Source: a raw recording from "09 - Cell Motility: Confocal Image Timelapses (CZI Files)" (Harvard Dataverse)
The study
Live cells with a constitutive red reporter were imaged hourly in hydrogels (3D culture inferred). Species, cell type and gel composition are not stated. Conditions are Control, Stiff and CondMed (inferred: untreated, gel stiffening, conditioned medium), each with three gels and three fields per gel, in four sessions.

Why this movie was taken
It is one routine recording from a cell-tracking collection, not chosen for an event: CondMed, gel 2, field 3. Left, grey: red reporter, maximum projection of 27 confocal planes (nominal step 5.67 µm). Right: the same signal in red over brightfield (middle plane only), used by the authors to track gel drift. Both panels show one 639 µm field, 1.07 µm per pixel. Nine frames, 1 h apart, labelled hours 37-45 (file clocks suggest about 2 h later); hour 0, treatment timing and dose are unknown. Drift in xy and focus is uncorrected: motion shared by the whole field is gel or stage drift, and cells can brighten or fade by entering or leaving the imaged depth. Projection hides movement in depth; the brightest parts saturate. Brightfield also shows objects outside that depth, so lack of red does not mean lack of reporter. Large round outlines are unidentified.

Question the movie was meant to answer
Do individual cells move or change shape over these 8 hours, beyond any shared drift, and how?

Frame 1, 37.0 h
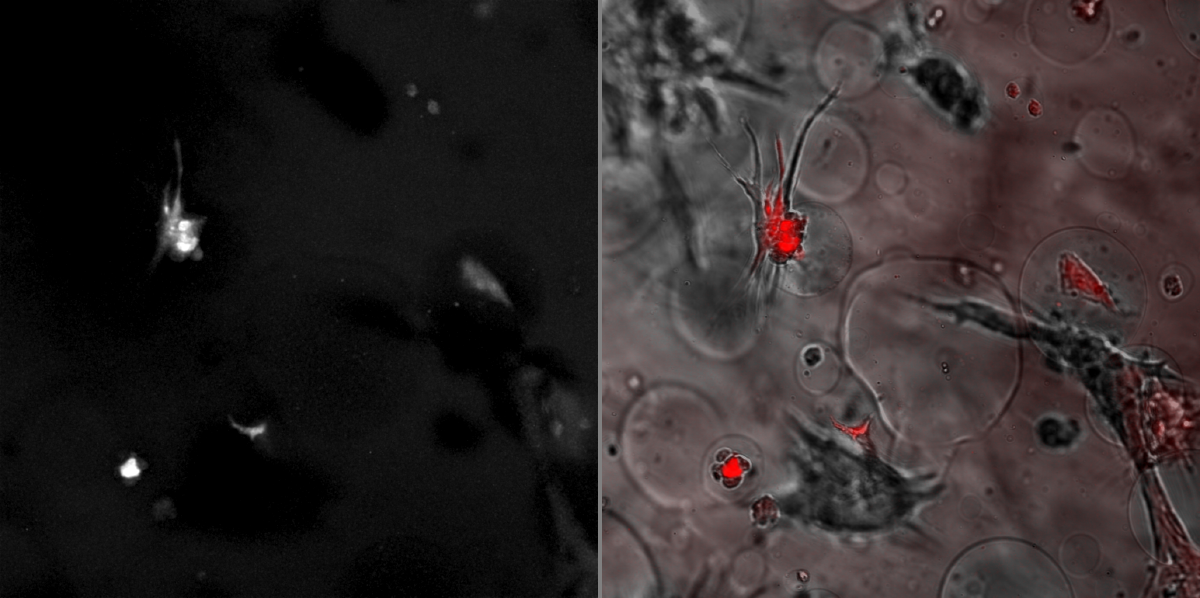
The system is a population of living cells inside a hydrogel, kept in what is inferred to be conditioned medium and carrying a constitutive red reporter that fills cell bodies and processes without reporting any signalling state. In 3D matrices generally, a cell advances by extending actin-driven protrusions, gripping the gel through adhesions and pulling with actomyosin, while it degrades the network or squeezes through it; secreted factors can alter each step. Hourly imaging asks which cells here do so.

At 37 h the cells are in strikingly different states. One multicellular-looking, lobed body sends out a fan of processes, the longest about 150 µm, so cells there have already invaded or spread into their surroundings. Not all of these processes carry visible reporter, so they may belong to more than one cell. A small stellate cell lies against a large dark, spiky mass, and branching strands run toward an extended reporter-positive network at the opposite side. By contrast, a brightly labelled body stays compact, ringed by rounded lobes; it could be a small cluster or a blebbing, perhaps dying cell. Several cells sit within round outlines, possibly pockets in the gel that would change their confinement. A single frame shows shape, not movement.

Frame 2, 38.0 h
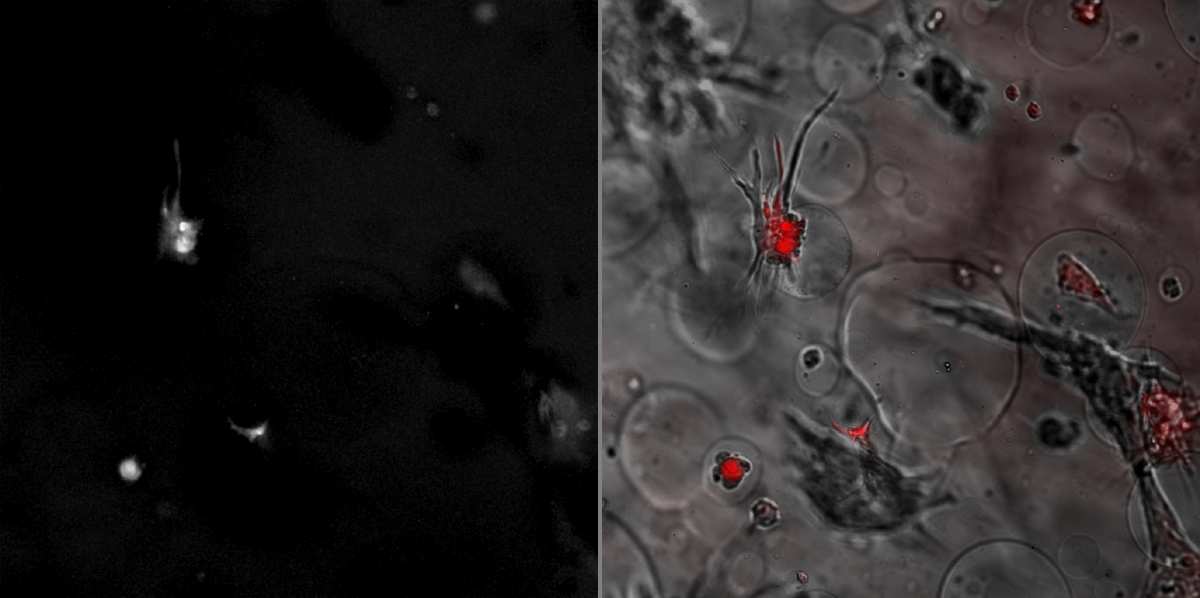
Over this hour most of the invaded cells hold their ground. In the fan-shaped group, the long process and the reporter-positive one beside it keep their length and tips, and the bright cell bodies stay put. Processes that persist like this are probably anchored by adhesions and stiffened by their cytoskeleton, although hourly sampling could miss brief cycles. One unlabelled process of the same fan differs: its outer 30 µm or so disappears while a dot stays at the old tip. It may have thinned, tilted out of focus or partly withdrawn.

The dark mass loses a blunt extension toward its small rounded neighbour, opening a gap of roughly 30-40 µm. The neighbour stays in place, so this looks like local retraction, though part of the mass could have tilted away. The small stellate cell keeps its arms against the mass and at most changes their angle slightly. Reporter fades across many cells and the background together, while several dark bodies change in sharpness, so a focus or illumination shift explains this better than lost expression. The same shift could account for the compact cell's rounder, dimmer look; its surrounding lobes remain, so neither death nor recovery is shown.

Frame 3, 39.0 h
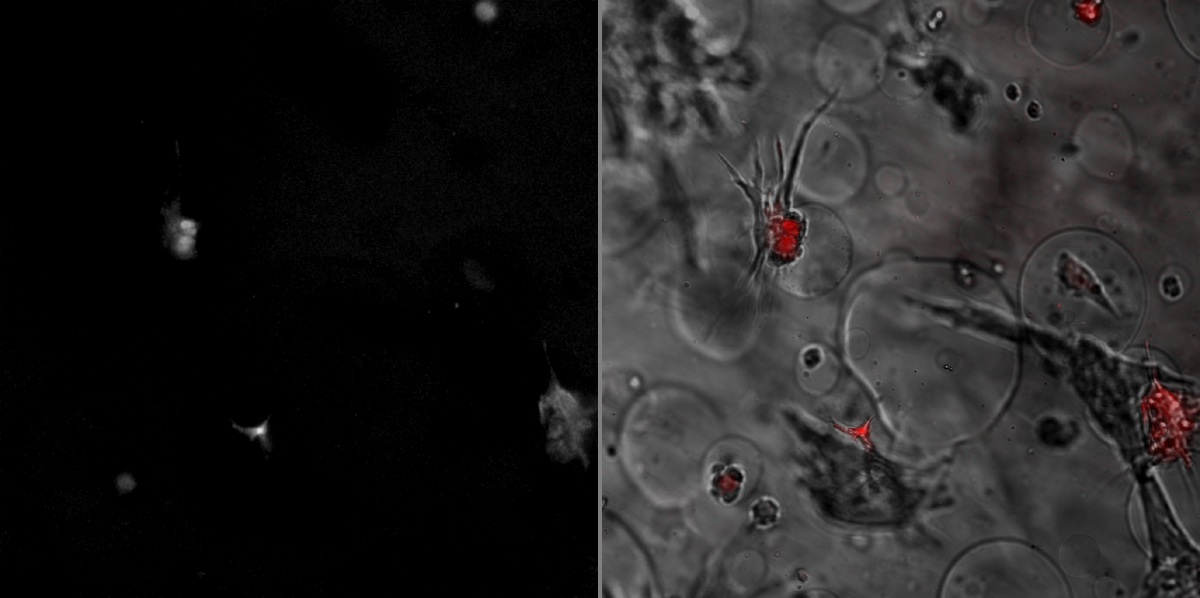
The compact, lobed body is the clearest mover this hour. It shifts by roughly 15 µm toward one side of its round outline, while that outline and the rounded neighbour beside it stay put, so shared drift cannot explain it. It extends no visible protrusion, so it may be rolling or settling within a soft or fluid-filled pocket rather than crawling. Its lobes also change arrangement, but its weaker reporter could reflect a change in depth and does not establish death.

The fan-shaped group remains anchored by its longest process and by the reporter-positive one, whose tip moves no more than about 3 µm in brightfield even as its reporter dims, which argues for a depth change rather than full retraction. The unlabelled process that lost its outer part at 38 h is still incomplete, with only a dot at its old tip, so thinning, tilting and withdrawal remain open for that one. The stellate cell holds its place, with one arm more distinct, perhaps from modest extension or better focus. Fine projections sharpen on the opposite network while other cells fade, so new outgrowth there remains unproven.

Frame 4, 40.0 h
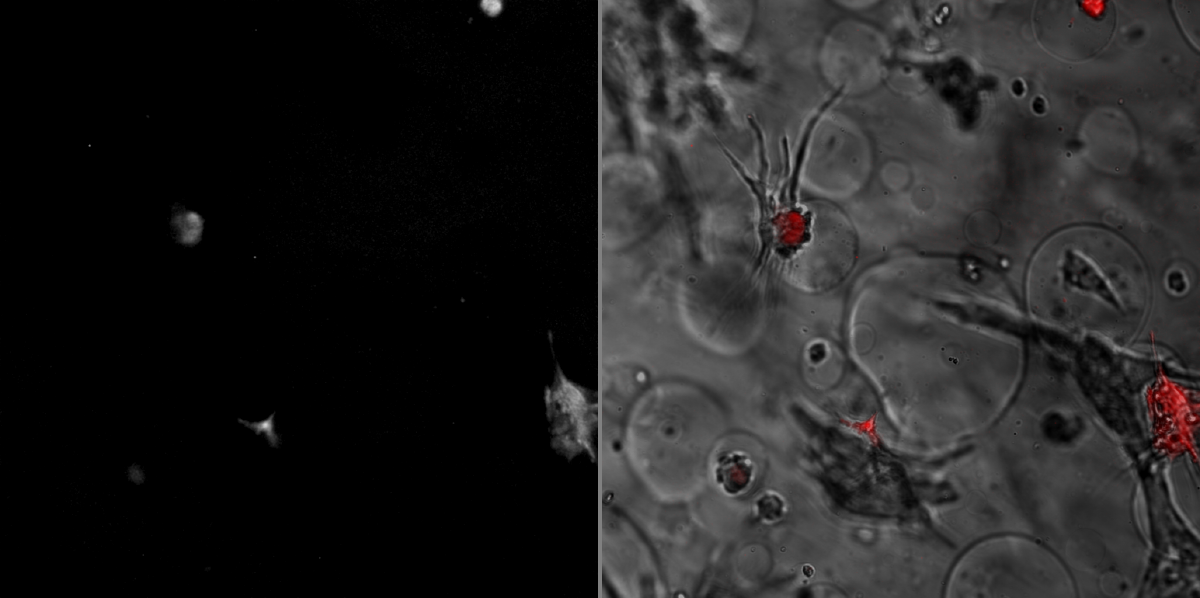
The compact, lobed body has again moved independently of its surroundings. After discounting the shift of several micrometres shared by the whole field, it has come off the edge of its round outline and about 5-8 µm back toward the centre. Its few large lobes have become a more even rim of smaller ones around a dimmer reporter core. Displacement that partly reverses suits a weakly anchored body rocking or being jostled in a soft pocket better than directed crawling. The reshaped rim could be blebbing, in which cortical contractility pushes membrane outward, or cells rearranging or turning within a cluster; death is still unproven.

The fan-shaped group keeps its processes although reporter has faded from them. The unlabelled one that was incomplete at 38-39 h is whole again along the same path to the same tip, so it had probably thinned or tilted rather than let go. The stellate cell keeps its arms, while the dark mass shows longer, more distinct processes on its far side, from extension or better focus. The opposite network's fine projection reaches about 5 µm further relative to its surroundings, a possible slow extension, but the network also brightens while other cells dim, so better depth sampling could contribute.

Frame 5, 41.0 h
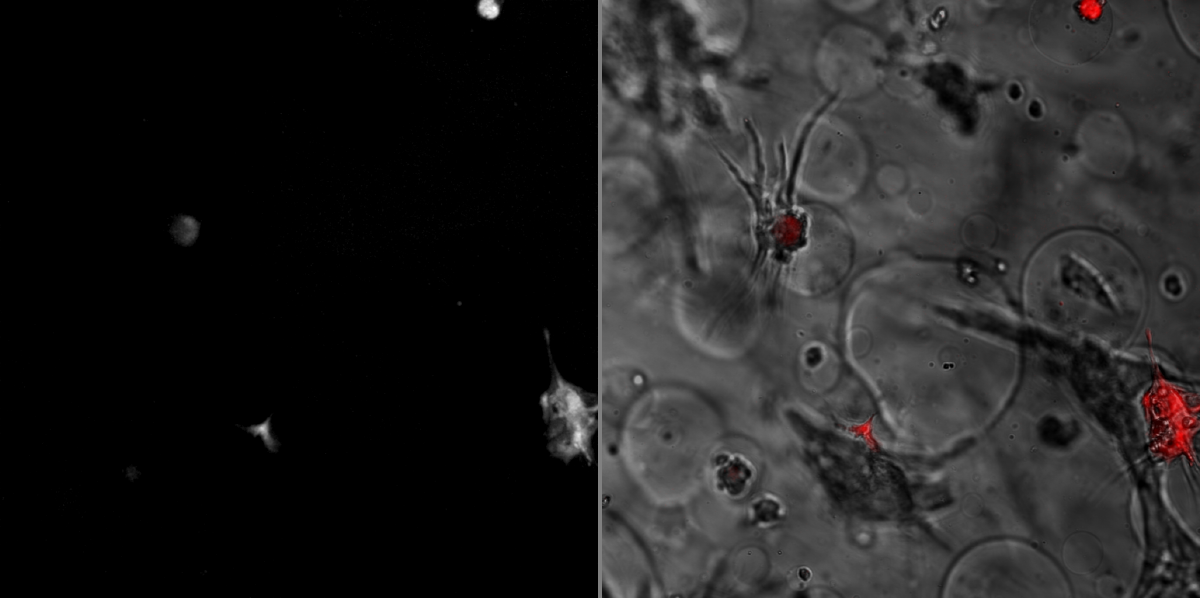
The compact, lobed body is still remodelling its surface but travels little. Once the 4-5 µm drift shared by the whole field is removed, it moves only about 3-6 µm, still back toward the middle of its pocket. Its even rim gives way again to a few distinct lobes, while its reporter nearly vanishes. Lobes that come and go with little net travel fit blebbing or cells turning within a cluster. The reporter loss could be leakage from a dying cell or a change in depth, and these frames cannot separate them.

The invaded cells stay anchored. The fan-shaped group moves only with the drift, and its lower strands sharpen while its body's reporter dims, as a focus change would produce. The stellate cell keeps its place, though its longest arm looks thinner in the reporter while its strand persists in brightfield. The opposite network's fine projection gains about another 5-6 µm relative to its surroundings, and its tip advances in brightfield as well as in the reporter, so brightening alone does not explain the gain. Slow, actin-driven extension is now the likelier reading, although a focus change could still uncover more of the tip.

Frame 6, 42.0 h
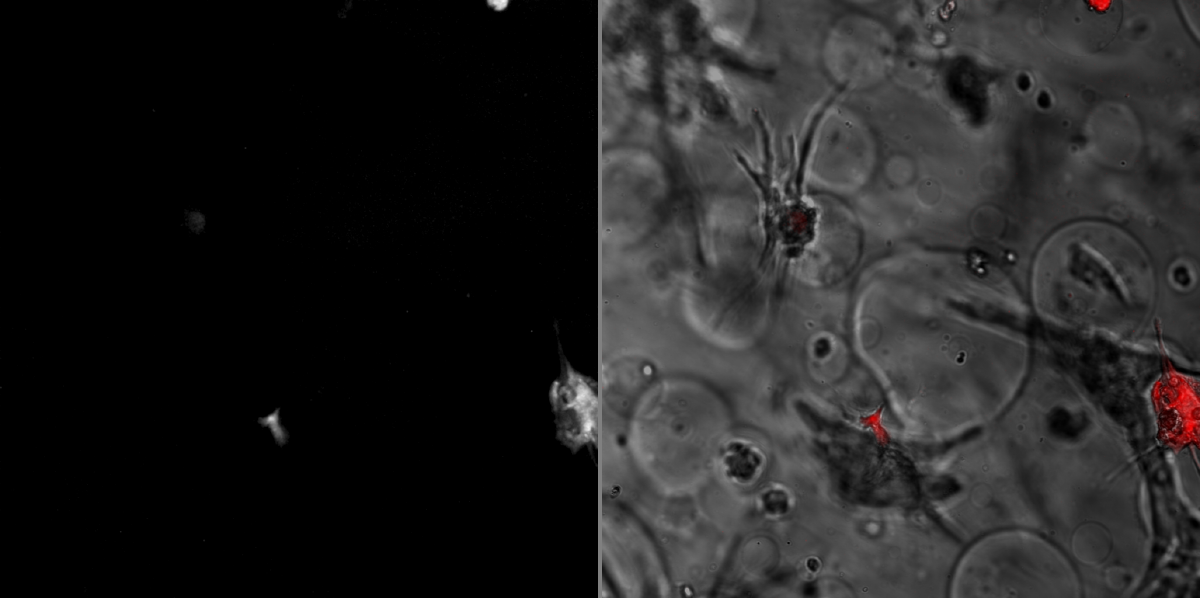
The anchored cells hold their positions while the compact body again reshapes its surface. Nearly everything shifts together by about 13 µm, which is gel or stage drift. Against that, the compact body moves only about 3-4 µm, and the lobe at one corner merges into a rounder, fuller rim. Such reversible lobes still suit blebbing or cells turning within a cluster, not crawling.

The fan-shaped group keeps its main processes, and a rounded bud stands out again at its lower edge. Its reporter and the compact body's fade further, although both bodies stay fairly sharp in brightfield, so a depth change is not proved. The stellate cell and the network keep their reporter over the same hour, which argues against bleaching of the whole field; leakage and depth both remain possible, and death is unproven.

The stellate cell's labelled sideways arm looks about 9 µm shorter, but its strand persists to the same end in brightfield, so dimming or thinning is likelier than retraction. The opposite network's projection gains nothing beyond drift, so the extension seen up to 41 h has paused. A second thin process at the network's lower edge becomes distinct in brightfield, either growing or coming into focus from a strand that was faint before. Reporter-poor rounded areas stand out in the network's body, perhaps nuclei, vacuoles or gaps between cells.

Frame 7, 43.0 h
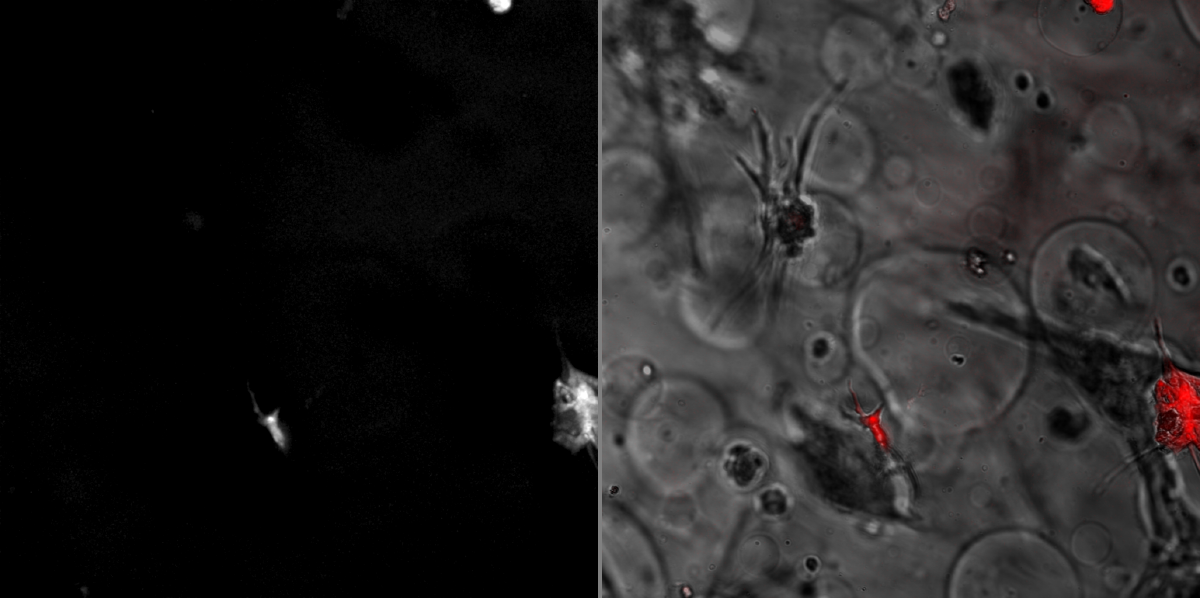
The small stellate cell now looks actively protrusive: over this hour it gains a thin, reporter-filled process reaching about 35-40 µm into the gel, away from the dark mass. Its branch point stays fixed and the field barely drifts, so the cell is extending or re-routing an arm rather than migrating. Actin-driven extension, with the rear still attached, would probably produce this. The cell also brightens, but brightfield shows no strand along this path at 42 h and a clear one now, so true outgrowth is likelier than the lighting up of an existing arm, unless that arm came from another depth. The short sideways strand persists in brightfield, so its earlier shortening was probably only lost label.

The dark mass beside it gives up its far side: the long processes there vanish and its edge draws in by about 45 µm, while its opposite end holds. It also blurs while nearby rounded cells stay fairly sharp. It may be contracting after losing adhesion there, or tilting out of focus; traction by the stellate cell is only a guess. Strands running from the stellate cell's rear are left exposed where the edge withdrew.

The fan-shaped group keeps its longest processes as its reporter fades further. The compact body stays within about 3 µm, its lobes distinct again. The upper projection of the opposite network gains no clear length, while its lower process sharpens and reaches perhaps 10 µm further.

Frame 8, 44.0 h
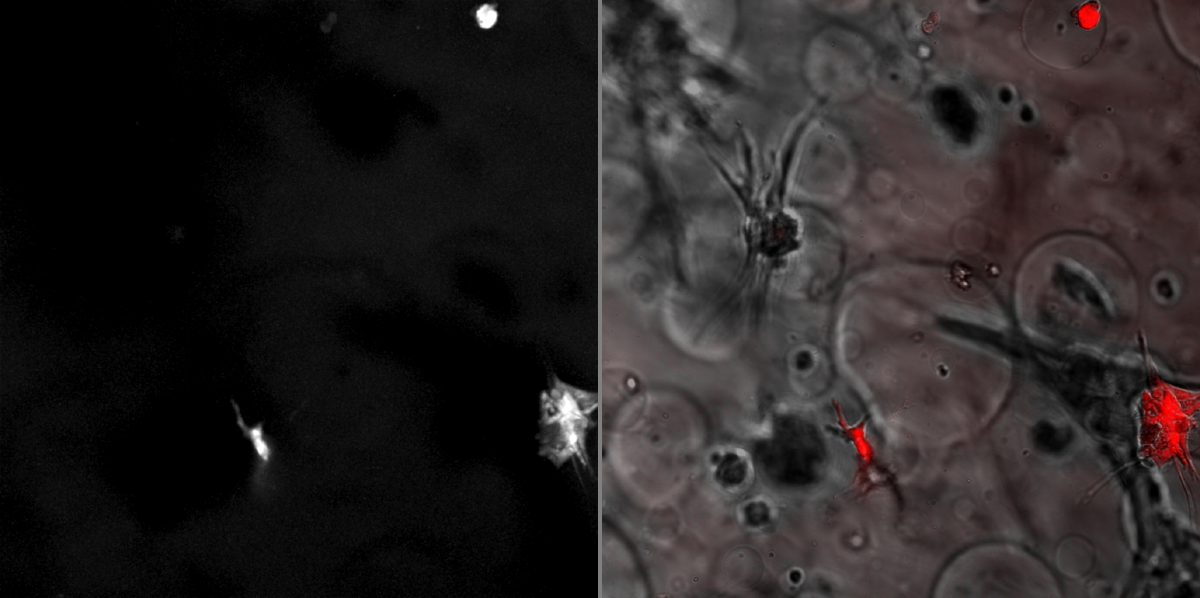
The dark mass beside the stellate cell has let go at one end and drawn in. Its long outline becomes a dense, rounded body about half as long, and its centre moves roughly 50 µm away from the cell once drift of about 20 µm is removed. Its leading edge also advances about 25 µm past where it was, so it shifts as well as rounds up. If the mass is a cell aggregate, actomyosin contraction after lost adhesion could do this. It is also blurred, and another dark mass smooths too, so tilting or focus probably contributes.

The stellate cell keeps its branch point, so the withdrawal makes the traction guessed at 43 h less likely. Its new arm persists, thicker and perhaps a few micrometres shorter. Faint labelled strands now show at its opposite end; because strands already ran from its rear across the mass in brightfield, they were probably uncovered rather than newly grown.

The compact body resumes independent movement, about 8-9 µm away from its rounded neighbour, with a distinct lobe at its edge, still without a crawling protrusion. The fan-shaped group and the opposite network's projection show no clear extension; drift brings more of that network into view.

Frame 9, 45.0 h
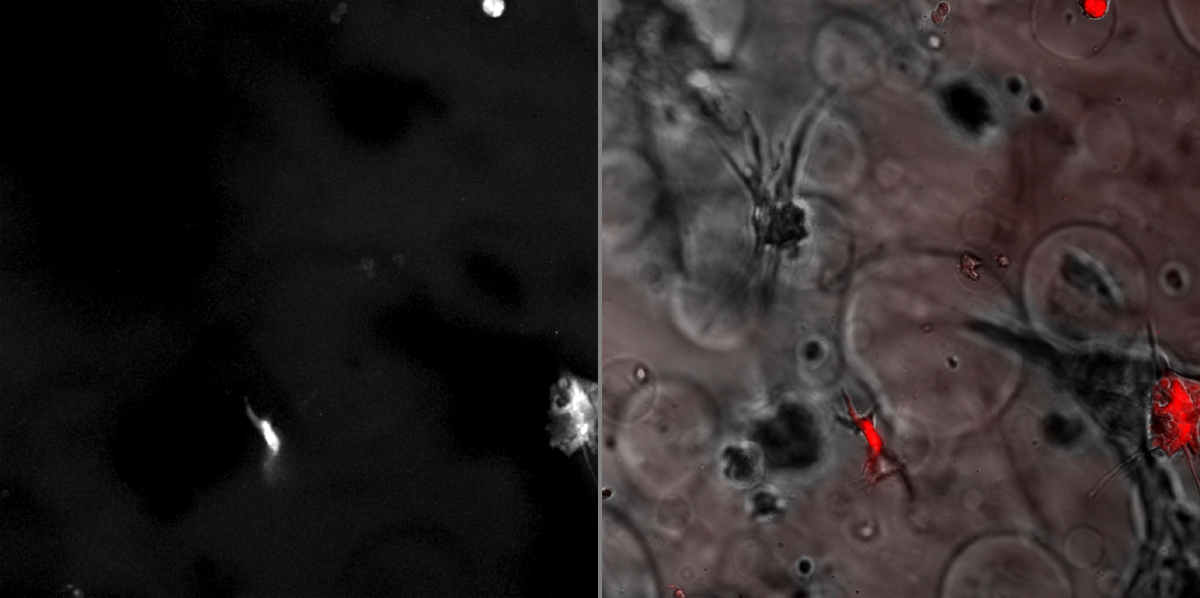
The dark mass keeps drawing away from the stellate cell, continuing the withdrawal seen at 44 h, but more slowly. Once the roughly 13 µm shift shared by the whole field is removed, it moves about 14 µm, widening the gap to the cell and reaching the edge of the compact, lobed body. If the mass is a cell aggregate, it may be contracting or sliding after losing adhesion there, though its blur still allows tilting in depth. The compact body shifts only about 4 µm and loses the side lobe it showed at 44 h, perhaps pressed by the mass or reshaping itself as it did before.

The stellate cell stays put and keeps both its new arm and the opposite strands, so that outgrowth was not a brief probe. The fan-shaped group holds its longest processes with almost no visible reporter, and the opposite network shows no clear extension. The compact body's reporter does not return, even though the background haze is strong again, so its loss remains unexplained: leakage and depth are both still possible.

Over these 8 hours, then, cells mostly reshape or shift locally. The dark mass is displaced most, but by drawing in and rounding up, and no labelled cell clearly migrates far.

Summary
Cells in this gel can hold onto their surroundings while reshaping locally. Anchored cells probably rely on adhesions and cytoskeleton to maintain processes, and contraction or lost adhesion can redraw an outline without crawling.

The fan-shaped group kept its longest processes from 37 to 45 h while its reporter faded almost completely. One unlabelled process lost its outer part at 38-39 h and regained it at 40 h; the short labelled one ended about 10 µm shorter. The compact, lobed body shifted about 15 µm by 39 h, partly returned by 41 h, then moved 8-9 µm by 44 h. It repeatedly reshaped its lobes but showed no crawling protrusion. The stellate cell gained a thin arm by 43 h and kept it at 45 h. The neighbouring dark mass lost an extension at 38 h, gave up its far processes by 43 h, rounded by 44 h with its centre moving about 50 µm, and moved another 14 µm by 45 h. The opposite network held its place; its upper projection advanced about 10 µm from 39 to 41 h and stopped, and a second process at its lower edge, faint at 41 h, was distinct from 42 h.

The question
The movie answers this partly. Shape change beyond shared drift is clear: the stellate cell's arm appears between 42 and 43 h, and the dark mass withdraws between 42 and 45 h. The compact body moves relative to its round outline, mostly between 38 and 39 h, although this may be passive. The fan-shaped group mainly shows persistence.

No labelled cell followed throughout clearly migrates far. The dark mass moves most, by drawing in. Slow migration, brief protrusive cycles and movement in depth remain poorly tested by hourly projections with focus drift. Effects of conditioned medium cannot be judged from one field.

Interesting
The stellate cell extends its arm as the dark mass withdraws, and labelled strands appear where the mass had been (43-45 h). Similar strands already ran across the mass in brightfield, so uncovering is likelier for them; the new arm may be true outgrowth, perhaps freed by lost contact. The timing is fairly certain, the cause is not. Labelling both bodies, imaging every few minutes and inhibiting myosin or cutting the contact would test it.

The fan-shaped group and compact body lose their reporter while their outlines persist, and neither recovers by 45 h. The network and stellate cell brighten meanwhile, which argues against bleaching of the whole field. Another field of this gel also has cells fading while others brighten, and there and in a Control field the haze dips and returns, so imaging contributes. Depth change and leakage remain possible; confidence in either is low. A viability dye and deeper stacks would separate them.

The network's two thin processes could be outgrowth into the gel. Confidence is moderate for the upper one, whose tip advances in both channels, and low for the lower, because focus changed. Membrane or actin labelling with brightfield at every depth would show whether the tips advance.

